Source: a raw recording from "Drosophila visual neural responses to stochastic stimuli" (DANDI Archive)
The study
The authors imaged neurons of the motion-detection circuit in the optic lobe of living fruit flies viewing visual stimuli. They altered ion channel expression in single cell types to ask how the timing of inputs to the direction-selective T4 and T5 cells relates to the speed tuning of motion detection. Tm3 is an excitatory medulla input to T4.

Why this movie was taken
It is one of many recordings, made to compare the responses of a cell type in control and manipulated flies. This is a female control fly with no manipulation listed (Tm3_GC6f). Tm3 neurons express GCaMP6f (brighter when calcium rises; 930 nm excitation). There is one greyscale panel. The clip is an excerpt, 0 to 59.69 s, 195 frames, each averaging 4 raw frames (about 0.31 s per frame), so faster changes are blurred. Times assume 13 Hz imaging; the file also says 3 Hz, taken to be an error. Frames appear already motion-corrected (black margins or jumps possible), are smoothed by 1 px, and have fixed contrast; bleaching is uncorrected. Scale and orientation are unknown. The stimulus during this clip is not stored; horizontal stripes or uniform flicker are probably stray stimulus light. The clip was not chosen for its content and may be uneventful.

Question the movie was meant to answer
Does Tm3 fluorescence change over this minute, and if so where, when and how strongly?

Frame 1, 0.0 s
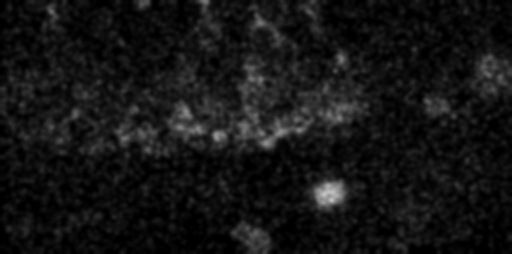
Tm3 neurons are columnar cells that carry brightness increments through the medulla. From other work, their cell bodies lie in the medulla cortex, their dendrites take input mainly from L1 and L5 in distal layers, and their axons release acetylcholine onto T4 dendrites in layer M10 before continuing to the lobula. L1 hyperpolarizes to light, and its inhibitory glutamate is thought to flip the sign, so Tm3 depolarizes at light ON. Calcium then enters through voltage-gated channels and GCaMP6f brightens, as a slower, smoothed proxy for voltage. Tm3's timing relative to T4's other inputs helps set motion speed tuning, and this unmanipulated female provides the reference.

Here the Tm3 processes form a beaded layer of arbors or synaptic swellings, with thin neurites on one side that probably run along the columns. Which medulla layer this is remains uncertain. Rounded profiles lie outside the layer, one much brighter than the rest; they are probably cell bodies, though neurites cut in cross-section are possible. Most of the layer is dim and patchy, consistent with low calcium, but sparse photons and uneven expression would look the same. The bright profile may simply hold more indicator, so one frame cannot show whether any cell is responding.

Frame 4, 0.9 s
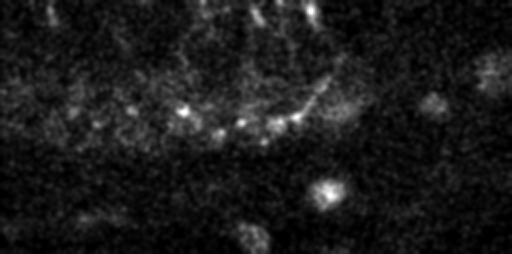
Several Tm3 processes become brighter together within about one frame. Between 0.6 and 0.9 s the strongest swelling roughly doubles, its neighbours rise with it and one connecting neurite becomes continuous, while the brightest rounded profile gains only about 15% over the whole interval. The columnar neurites beyond the layer had begun brightening earlier, from 0.3 s.

Calcium entry through voltage-gated channels in several depolarizing columns would explain this. The swellings should show it first and most, since a small volume near its channels fills faster than a cell body; where they are acetylcholine-releasing sites, such a rise would also increase output.

A small axial brain movement is an alternative, because swellings that sharpen as well as brighten could have come into focus. However, the diffuse patch beside the newly visible neurite gains signal at 0.3 s and then holds it, so nothing here clearly leaves the plane as the swellings appear. A calcium signal should keep the structures in place as it rises and falls; a focus shift should change which structures are visible. For now, a Tm3 response is the simpler reading, though unproven.

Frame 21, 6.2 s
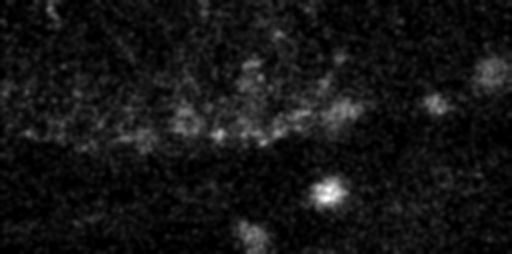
Tm3 calcium probably stays high across several columns for about four seconds and then falls. The swellings and connecting neurite seen at 0.9 s remain recognizable until about 5.2 s, with shared fluctuations such as a dimmer layer at 4.3 s. By 6.2 s the swellings have lost more than half their signal above background and the columnar neurites about four fifths, as expected if drive stops, calcium channels close, calcium is cleared and GCaMP6f unbinds it.

The brightest rounded profile follows a different course. It climbs gradually until about 5.5 s and has fallen only slightly by 6.2 s. Slow filling and emptying suits a cell body, whose large volume lies far from the sites of input, and a simple loss of focus would not produce two time courses.

The thin row of puncta along the layer's edge also stands out by 6.2 s. Its signal does not collapse with the swellings, so it is probably uncovered as they dim, although a small shift in plane could help. A single ON step would normally give Tm3 a transient response (PMC6845231), so the long bright phase suggests repeated brightness changes.

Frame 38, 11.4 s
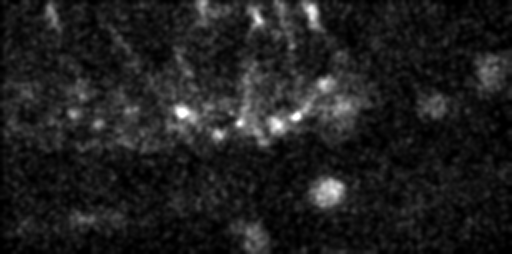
Tm3 neurons in several columns begin a second bright phase, most simply a renewed calcium rise. Through 9.5 s the layer stays dim while the bright rounded profile declines slowly, as clearance from a cell body would look. At 10.2 s the columnar neurites and the first swellings start up together, within one frame of each other. The swellings sag at 10.8-11.1 s and then reach their strongest by 11.4 s, with a connecting neurite joining some of them.

A shared ON input could depolarize these columns together, and calcium entry would lift dim neurites above the noise, including the faint streak on the cell-body side. The rounded profile gains only about a quarter in the same two seconds, so the small processes lead and the probable cell body lags.

The same swellings reappear at the sites they held at 0.9 s. The small rounded profile beside the layer moves and broadens slightly, so some displacement accompanies the onset, but it is a small fraction of a cell body's width. Stimulus timing is not available to tie the rise to a visual event.

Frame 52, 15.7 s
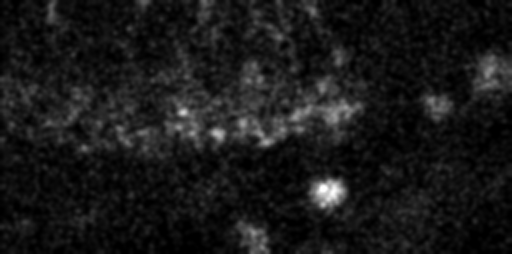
The Tm3 arbors stay bright for almost four seconds and strengthen on the way, then lose most of that signal between 15.1 and 15.7 s. The swellings fluctuate around a rising level, strongest at about 14.5-14.8 s. The brightest rounded profile climbs steadily by roughly half over the same time, then is still near its peak at 15.7 s when the columnar neurites have fallen by more than half.

Repeated depolarization would explain this: each calcium influx renews the signal in small processes, while a cell body accumulates calcium slowly and gives it up slowly. Tm3 responds transiently to light steps in other work and acts as a band-pass filter (PMC7069908), so one ON step would not readily hold swellings bright this long. When drive ends, channels close, GCaMP6f can dim within a second and transmitter release would probably fall.

The patchier row along the layer's edge stands out by 15.7 s, much as at 6.2 s. It keeps its brightness as the swellings fade, so mostly it is uncovered, perhaps helped by a small shift of the brain.

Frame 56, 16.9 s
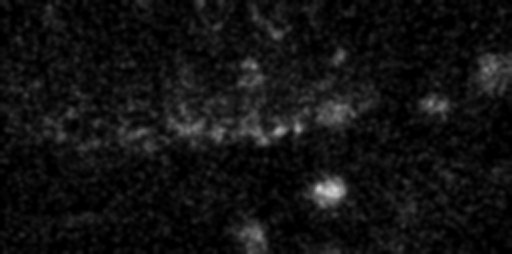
The Tm3 layer continues to lose signal over about a second, as falling calcium should look. From 16.0 to 16.6 s its diffuse signal and remaining swellings weaken while several edge swellings and the broad patch at the layer's end stay recognizable: channels have closed, pumps clear calcium and GCaMP6f unbinds it. By 16.6 s the strongest swellings are almost at their dim level.

The brightest rounded profile is still on its way down, losing about a quarter of its signal between 16.0 and 16.9 s. That lag fits a cell body emptying more slowly than small processes, and the smaller rounded profiles fade more modestly, with more scatter. Slight defocus could add to the loss but would not by itself delay the rounded profiles behind the layer.

At 16.9 s two compact swellings stand out along the edge and a hooked neurite sharpens among the columns while the haze fades further. One of these swellings was visible at 16.0 s, so it is not newly recruited. This is one noisy frame, and it need not be a local calcium event.

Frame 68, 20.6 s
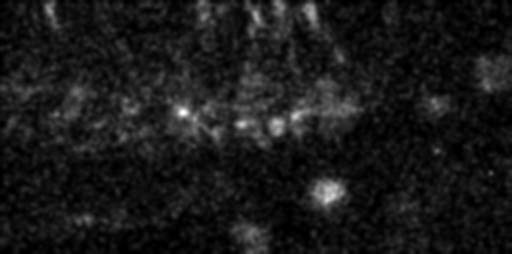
Tm3 arbors in several columns brighten together from 20.3 s, which makes a calcium response to a recurring stimulus likely. Until 20.0 s the layer stays near its floor and its edge swellings stay recognizable. Then the columnar neurites, spaced swellings and faint cell-body-side streak return within two frames. The strongest swelling more than triples by 20.6 s, while the brightest rounded profile gains about a third from its lowest point.

The timing matters most. Bright periods began near 0.3-0.9, 10.2-11.4 and now 20.3-20.6 s, and the first two ended near 5-6 and 15 s, roughly five seconds on and five off. A repeating visual stimulus would do this: sustained motion or flicker could keep re-depolarizing Tm3, reopening calcium channels and raising transmitter release.

Movement is not excluded as a contributor, since the fly may move at each stimulus onset. But the same swellings come back at the same sites, which favours changed activity over changed position. If the rhythm is real, the arbors should dim near 25 s.

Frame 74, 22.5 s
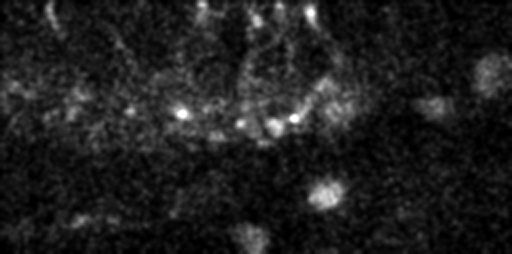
The Tm3 arbors hold their bright configuration through these two seconds, as expected if the cells are still in an excited phase. The spaced swellings, the columnar neurites and the process climbing from the layer's edge toward the columns all persist. From other work, a single ON step gives Tm3 a mostly transient response, so holding calcium up would probably need repeated brightness changes, such as moving edges or flicker, each reopening calcium channels before the indicator decays.

The swellings fluctuate without a trend: several soften around 21.5-21.8 s and are compact again at 22.5 s. I would not read these as separate calcium events. At 21.5 s the brightest rounded profile briefly looks flattened, which a cell body would not do in a third of a second, so small brain movements or photon noise probably contribute. At 22.5 s the small rounded profile beside the layer is broad, as at 11.4 s, so plane position may still covary with the bright phases. The predicted dimming near 25 s remains untested.

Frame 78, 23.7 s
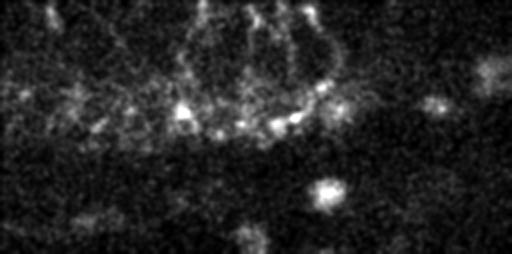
The Tm3 arbors strengthen within their bright phase, with no sign yet of the dimming expected near 25 s. The main swellings soften at 23.1 s, then rise to their highest level so far by 23.4-23.7 s. The rounded profiles outside the layer rise too, the brightest by nearly a fifth since 22.8 s. If calcium explains the phase, entry is now outpacing clearance, and the probable cell bodies are still accumulating it.

At 23.7 s several columnar neurites can be followed almost continuously into the layer, one of them curving into the process that carries the bright swellings at its edge. This supports reading the swellings as parts of columnar Tm3 arbors, although the layer is not identified and they could be input or output sites.

The neurites and the cell-body-side streak stay strong alongside the swellings, so the streak behaves as another responding process. The small rounded profile beside the layer becomes more compact, so a slight change of plane may contribute, but the shared rise suits stronger depolarization better.

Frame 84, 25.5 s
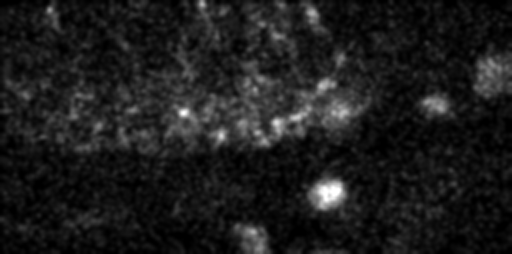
Tm3 calcium probably falls across several columns at the end of this interval, close to when the five-seconds-on, five-off rhythm predicted. Until 25.2 s the bright phase holds, with swellings softening and recovering (the chain is weaker at 24.3 s) but no steady decline. Then, within one frame, the strongest swelling loses about 40% of its signal and shrinks to a small spot, while the chain along the layer's edge and the columnar neurites dim.

Most of these structures remain in place. The brightest rounded profile has just reached its highest level so far, at 25.2 s, and loses only about a tenth in this frame. If drive to Tm3 stops, calcium channels close, calcium is cleared and GCaMP6f can lose much of its signal in a few tenths of a second in small processes, while a cell body lags. Acetylcholine release would probably drop too.

The timing strengthens the case for a recurring visual stimulus. However, this is a single frame, and a small focus shift timed to the stimulus could contribute. If the rhythm holds, the arbors should stay dim until about 30 s.

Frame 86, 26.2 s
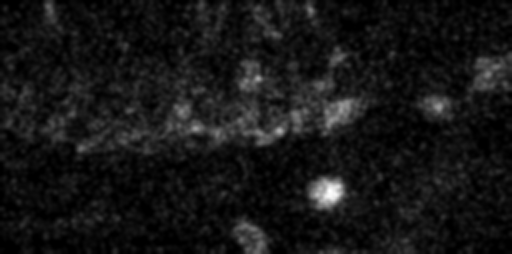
The Tm3 arbors continue into the dim phase, so the fall at 25.5 s was not single-frame flicker. Most of the further loss comes by 25.8 s, when the spaced swellings lose their compact cores and the columnar neurites weaken. By 26.2 s the diffuse signal between swellings is lower too. The brightest rounded profile falls only from its peak by about a fifth. A fast loss in small processes and a slower one in the probable cell body fits calcium clearance after entry stops, and Tm3 output to T4 would probably drop with it.

By 26.2 s a thin line of processes traces the layer's edge and a compact patch stands out among the columns, much as at 6.2 s. The compact patch has not brightened since 25.2 s and the edge line is fading, so both are mainly uncovered as brighter neighbours dim. The curved look of the profile on the cell-body side appears in one frame and may be noise.

Some movement does accompany the change: the rounded profiles step together by a small fraction of their width. Stimulus-locked calcium probably dominates, with a small stimulus-locked displacement added.

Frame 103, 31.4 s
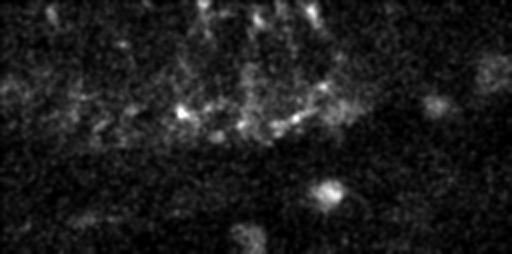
Tm3 neurons in several columns enter a fourth bright phase, as the roughly ten-second rhythm predicted. Until 29.2 s the arbors stay dim near their floor. The rounded profiles outside the layer keep fading together over about three seconds after the swellings have gone dark, as they should if these are cell bodies clearing calcium slowly.

From 30.2 s the signal returns. The columnar neurites and the climbing process brighten clearly by 30.5 s, with the first swellings rising alongside; the swellings sag near 31.1 s and are strongest at 31.4 s. The neurites lead slightly, as they did at the second onset. The brightest rounded profile gains only about a third by then. A renewed visual drive could depolarize these columns, with repeated brightness changes building calcium in the swellings over about a second.

Four onsets near 0, 10, 20 and 30 s make a periodic stimulus likely. Some stimulus-timed displacement may accompany it, but the returning cell-body-side streak is better read as a process that fills with calcium in each bright phase than as one moving into view.

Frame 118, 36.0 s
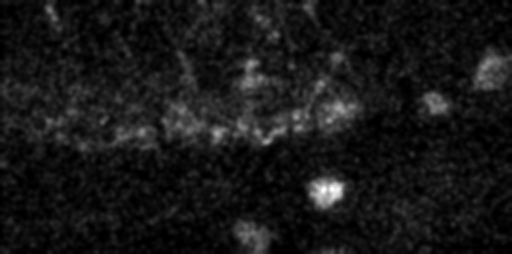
The Tm3 arbors stay bright until about 35.4 s, then lose most of that signal by 36.0 s, close to the five-seconds-on, five-off schedule. During the bright phase the chain of swellings softens and recovers (weaker at 32.9 s, compact again at 33.8 s), while the brightest rounded profile gains roughly a quarter. If calcium sustains the phase, recurring depolarization must be offsetting clearance in small processes and slowly loading the probable cell body. When that drive stops, calcium and transmitter release would fall together.

At the end, strong swellings and columnar neurites fade in two frames while the rounded profile is still near its peak. The broad patch at the layer's end loses up to a quarter of its signal, so it takes part in the fall.

The thin kinked process along the edge and the compact patch among the columns are easier to see at 36.0 s, but both were already about as bright at 35.4-35.7 s. They are mostly uncovered. The cell-body-side streak weakens near 34.5 s, then recovers before fading with the arbors. The rounded profiles also step slightly in position, so a small displacement recurs with the stimulus without explaining most of the loss.

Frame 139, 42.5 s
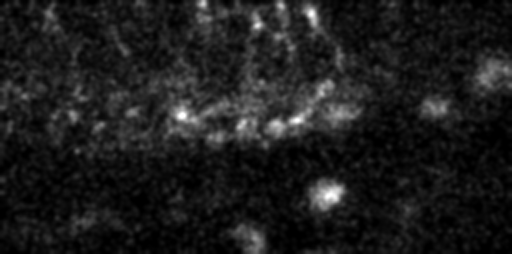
Tm3 neurons in several columns enter a fifth bright phase, on schedule but more weakly than before. Until about 39.7 s the layer is near its floor. The brightest rounded profile keeps declining until about 39.4 s, well after the layer settled, which fits slow calcium clearance from a cell body.

At 40.3-40.6 s the swellings, columnar neurites and cell-body-side streak brighten together, about ten seconds after the previous onset. They then sag: by 41.2 s much of the gain is lost, and only from 41.5 to 42.5 s do neurites and swellings climb again, several of them at positions they already occupied. The strong look at 42.5 s is therefore the second step of a rise that had already begun. Renewed depolarization opening calcium channels would do this, perhaps in bursts set by separate brightness changes, and would probably raise transmitter release onto T4.

The rounded profile has by then gained less than half of its trough signal, lagging the small processes. The process climbing toward the columns sharpens and the small profile beside the layer shifts slightly, so a small displacement again accompanies the onset.

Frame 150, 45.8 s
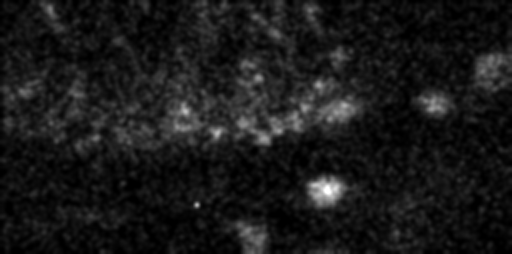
Tm3 neurons in several columns leave their fifth bright phase between 45.2 and 45.8 s, close to the expected schedule. If calcium sustained that phase, loss of visual drive would now close calcium channels, let pumps clear calcium and reduce acetylcholine release. The brightest rounded profile, still near its peak at 45.5 s, has lost only about a tenth by 45.8 s while the columnar neurites have lost most of their signal.

Until then the arbors fluctuate. At 44.0 and 44.6 s the swellings and columnar neurites dim together largely in place, then at 45.2 s most are at or near their strongest of the phase. Shared dips in swellings and neurites could be uneven calcium entry under repeated brightness changes.

One fluctuation looks more like movement. At 44.6-44.9 s structures along the layer's edge fall clearly below their own dim-phase level while the main swellings stay bright, which falling calcium would not do selectively. They return by 45.2-45.5 s. A brief displacement probably occurred there. The small spot among the columns comes and goes from frame to frame and says little. The final drop involves swellings and neurites while edge structures persist, which fits a calcium fall.

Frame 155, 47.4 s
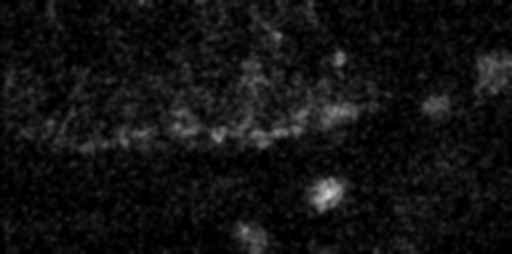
The Tm3 arbors settle into their dim phase, with a fast loss followed by a slower one, as after 25.5 s. By 46.2 s the columnar neurites and the swellings climbing toward the columns have weakened; over the next second the diffuse signal among the columns keeps falling. If visual drive has stopped, closed calcium channels and continued clearance would produce this, and acetylcholine release would probably fall too.

Several swellings along the layer's edge stay in place while fading, which suits falling calcium. By 47.4 s the edge forms a nearly continuous thin beaded row. It has not gained brightness, so loss of the surrounding haze probably uncovers processes that hold resting indicator; a slight plane shift could add to the effect.

The rounded profiles dim more slowly than the arbors. The brightest holds its level from 46.2 to 46.8 s and then falls by roughly a sixth by 47.4 s. This lag behind the layer recurs from cycle to cycle and is what cell bodies should show if they clear calcium more slowly than fine processes.

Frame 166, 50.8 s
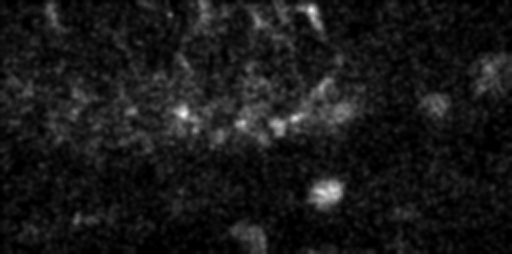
Tm3 neurons in several columns enter a sixth bright phase between 50.2 and 50.8 s, again on the ten-second schedule. Until 49.8 s the arbors stay at a dim, flickering floor without a clear further decline, as expected if calcium has returned to rest, while the brightest rounded profile finishes its slower decline near 49.5 s. Columnar neurites, the process climbing toward the columns and several compact swellings then brighten within two or three frames, and the brightest rounded profile gains about a tenth. Renewed visual drive could depolarize these cells, opening calcium channels and probably raising acetylcholine release. Six onsets close to ten seconds apart favour an external pacemaker, such as a repeating stimulus.

The strongest swelling lies slightly inside the edge row seen in the dim phase, and part of that row is lost in the returning haze. The edge process keeps most of its brightness, so much of this is masking by brighter neighbours. The small spot among the columns dims, however, and the rounded profiles step slightly in position, so a small stimulus-timed displacement probably accompanies the response. The returning cell-body-side streak behaves like the other responding processes.

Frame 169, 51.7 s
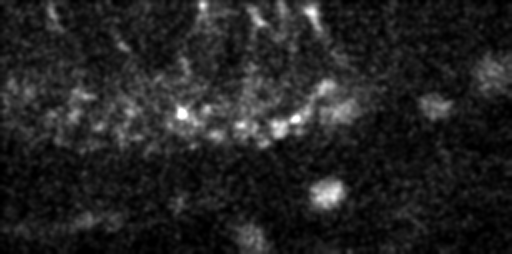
The Tm3 neurons strengthen their sixth bright phase in a second step that looks like calcium building up. After a slight dip at 51.1 s, the same swellings seen at 50.8 s brighten in place through 51.4 and 51.7 s. The columnar neurites and fainter swellings toward the far end of the layer rise with them. The brightest rounded profile also climbs, by about a fifth, and the smaller ones follow. If visual drive keeps depolarizing these columns, each calcium influx would add to the last before pumps clear it, so GCaMP6f would climb over about a second and acetylcholine release would probably rise too.

The fifth onset also came in two steps with a sag between them, so separate brightness changes may be driving separate influxes. The structures differ little between the two steps here, which argues for changed activity over changed position. By 51.7 s the climbing process becomes nearly continuous and a new neurite fragment appears among the columns; calcium could reveal both. The curved profile on the cell-body side looks rounder, but its outline varies from frame to frame, so slight movement or noise is enough.

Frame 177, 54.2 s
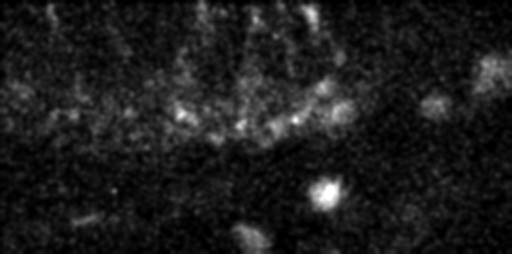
The Tm3 neurons hold their sixth bright phase as a fluctuating plateau, sagging at its end. The swellings drop back at 52.0 s and recover by 52.3-52.9 s, so the build-up seen at 51.7 s does not continue in the fine processes. From 53.8 to 54.2 s the swellings weaken, mostly in place, while the columnar neurites change less uniformly. A pause or adaptation in drive could let calcium clearance outpace entry and reduce acetylcholine release.

The rounded profiles take the opposite course. The brightest climbs by about a fifth from 52.0 s and stays high, and the others are level or slightly brighter. A slow ramp while the swellings merely fluctuate is what somatic calcium accumulation should look like, and similar ramps occurred in earlier bright phases. This supports reading these profiles as Tm3 cell bodies.

The streak on the cell-body side contracts to a short bar and the patch at the layer's end becomes more compact by 54.2 s. A small plane shift may contribute to such details, but the shared rise of several separate profiles is better explained by calcium.

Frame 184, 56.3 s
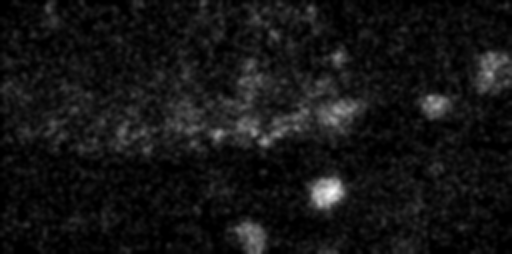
The Tm3 neurons reach one of the strongest points of their sixth bright phase at 54.8 s, then leave it over about 1.5 s, close to the expected end. From 54.2 to 54.8 s existing swellings brighten in place while the brightest rounded profile rises only slightly, to its peak for this phase. Another burst of calcium entry before visual drive stops would do this.

The fall is not smooth. Most swellings are weaker at 55.1 s and some recover partly at 55.4 s, when one in mid-layer is briefly as bright as before. Nearly all lose their compact cores by 56.0 s as the columnar neurites dim. Loss largely in place fits calcium clearance, with columns perhaps losing drive at slightly different times; acetylcholine release onto T4 would probably fall too. At 56.3 s, when the swellings are near their floor, the brightest rounded profile still keeps more than half of its rise, as a slowly clearing cell body would.

The kinked edge process stands out at 55.7-56.0 s as brighter swellings fade, and the cell-body-side streak fades with the neurites. The small profile beside the layer moves slightly and becomes compact, so a small displacement again overlaps the calcium fall.

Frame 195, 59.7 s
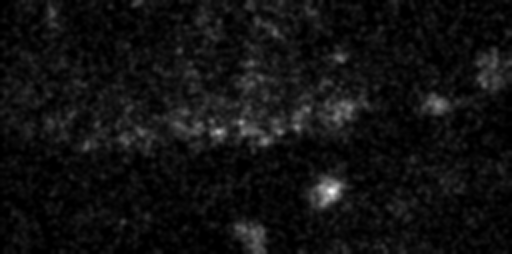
The Tm3 neurons spend the last three seconds in their dim phase, as the five-seconds-on, five-off rhythm predicts. If visual drive is off, calcium is probably near rest in the swellings and acetylcholine release onto T4 low. The kinked edge process stays recognizable while the haze around it and the patch at the layer's end fade slowly. The rounded profiles outside the layer fade until about 59 s. They return to the same low level they reached in earlier dim phases, so this is slow calcium clearance, with no sign of bleaching.

At 59.7 s several edge puncta look sharper, but the columnar neurites have not brightened, so this is not a convincing start to the phase due near 60 s.

Over the minute, Tm3 fluorescence rises in six cycles ten seconds apart: about two- to fourfold in the main swellings, four- to sixfold in most columnar neurites and about 1.4-fold in the rounded profiles. Fine processes switch within about a second and the probable cell bodies lag by most of a second. This favours a stimulus-driven calcium response. Small displacements recur with it, so the exact size of the response remains uncertain without stimulus timing or a calcium-insensitive reference.

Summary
Tm3 neurons carry brightness increments from the lamina to T4. In other work, light ON depolarizes them, calcium enters through voltage-gated channels and their terminals release acetylcholine. GCaMP6f reports that calcium slowly and indirectly.

Here, Tm3 processes in several columns alternated between dim and bright phases every ten seconds, about five seconds on and five off. The swellings were half-way up near 0.6, 10.8, 20.6, 30.9, 40.6 and 50.8 s, and half-way down near 5.7, 15.6, 25.7, 35.8, 46.0 and 55.9 s. Two other control flies show the same ten-second rhythm, which points to a repeating visual stimulus rather than one fly's own movement.

Fine processes and rounded profiles behaved differently. Swellings and neurites switched within about a second and then fluctuated around a plateau. The rounded profiles, probably cell bodies, climbed through most bright phases and emptied over two to three seconds. A simple loss of focus would not give these two time courses; calcium filling small and large compartments would. The profiles also shifted slightly with each phase, by about a tenth of their width, so some stimulus-timed movement (or its imperfect correction) was present. The cells ended the movie dim.

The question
Yes: Tm3 fluorescence changes in six cycles. Averaged over bright versus dim phases and after background subtraction, the main swellings rose 2.3- to 4.5-fold, three columnar neurites 4- to 6-fold (a fourth 2.4-fold), the patch at the layer's end 1.5-fold and the rounded profiles about 1.4- to 1.5-fold. The brightest profile is partly clipped at its peak, so its value is a lower bound. The fifth cycle was weakest. Dim levels returned to the same value each time (26.2, 47.4 and 59.7 s show the pattern), so bleaching was negligible.

Almost nothing dimmed when the swellings rose. The edge process and the compact patch kept nearly the same average brightness in both phases, so they were mostly uncovered in the dim phase; a few small spots did fall, which fits the small displacement. Most of the change is therefore probably calcium, but its exact share is unresolved because stimulus timing and a calcium-insensitive reference are missing.

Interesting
1. The probable cell bodies lagged the swellings by about 0.8 s, both rising and falling. About a second after each bright phase ended, swellings kept roughly a tenth of their rise and the brightest rounded profile about two fifths. Slow somatic calcium is likely, but one other control fly showed no clear lag in its dimmer cell bodies. Moderate confidence. Test by imaging single identified Tm3 cells at higher speed, with a red reference protein in the same cells.

2. Bright phases lasted about five seconds with no consistent decline in the swellings, although Tm3 responses to light flashes are transient (PMC6845231) and Tm3 is a band-pass filter (PMC7069908). Repeated edges or flicker may keep renewing calcium entry. The dips shared by swellings and neurites within bright phases may mark separate brightness changes, or small movements. Moderate confidence. Test by comparing single steps, flicker and moving edges with recorded timing.

3. Columnar neurites reached half of their rise before the swellings in all six cycles, by about a quarter of a second on average, and tended to sag slightly late in the phase. Calcium may rise and adapt faster in one Tm3 compartment. The lag is under one averaged frame, so confidence is low. Test by sparsely labelling single Tm3 cells, identifying their layers and line-scanning both compartments at known stimulus onset.

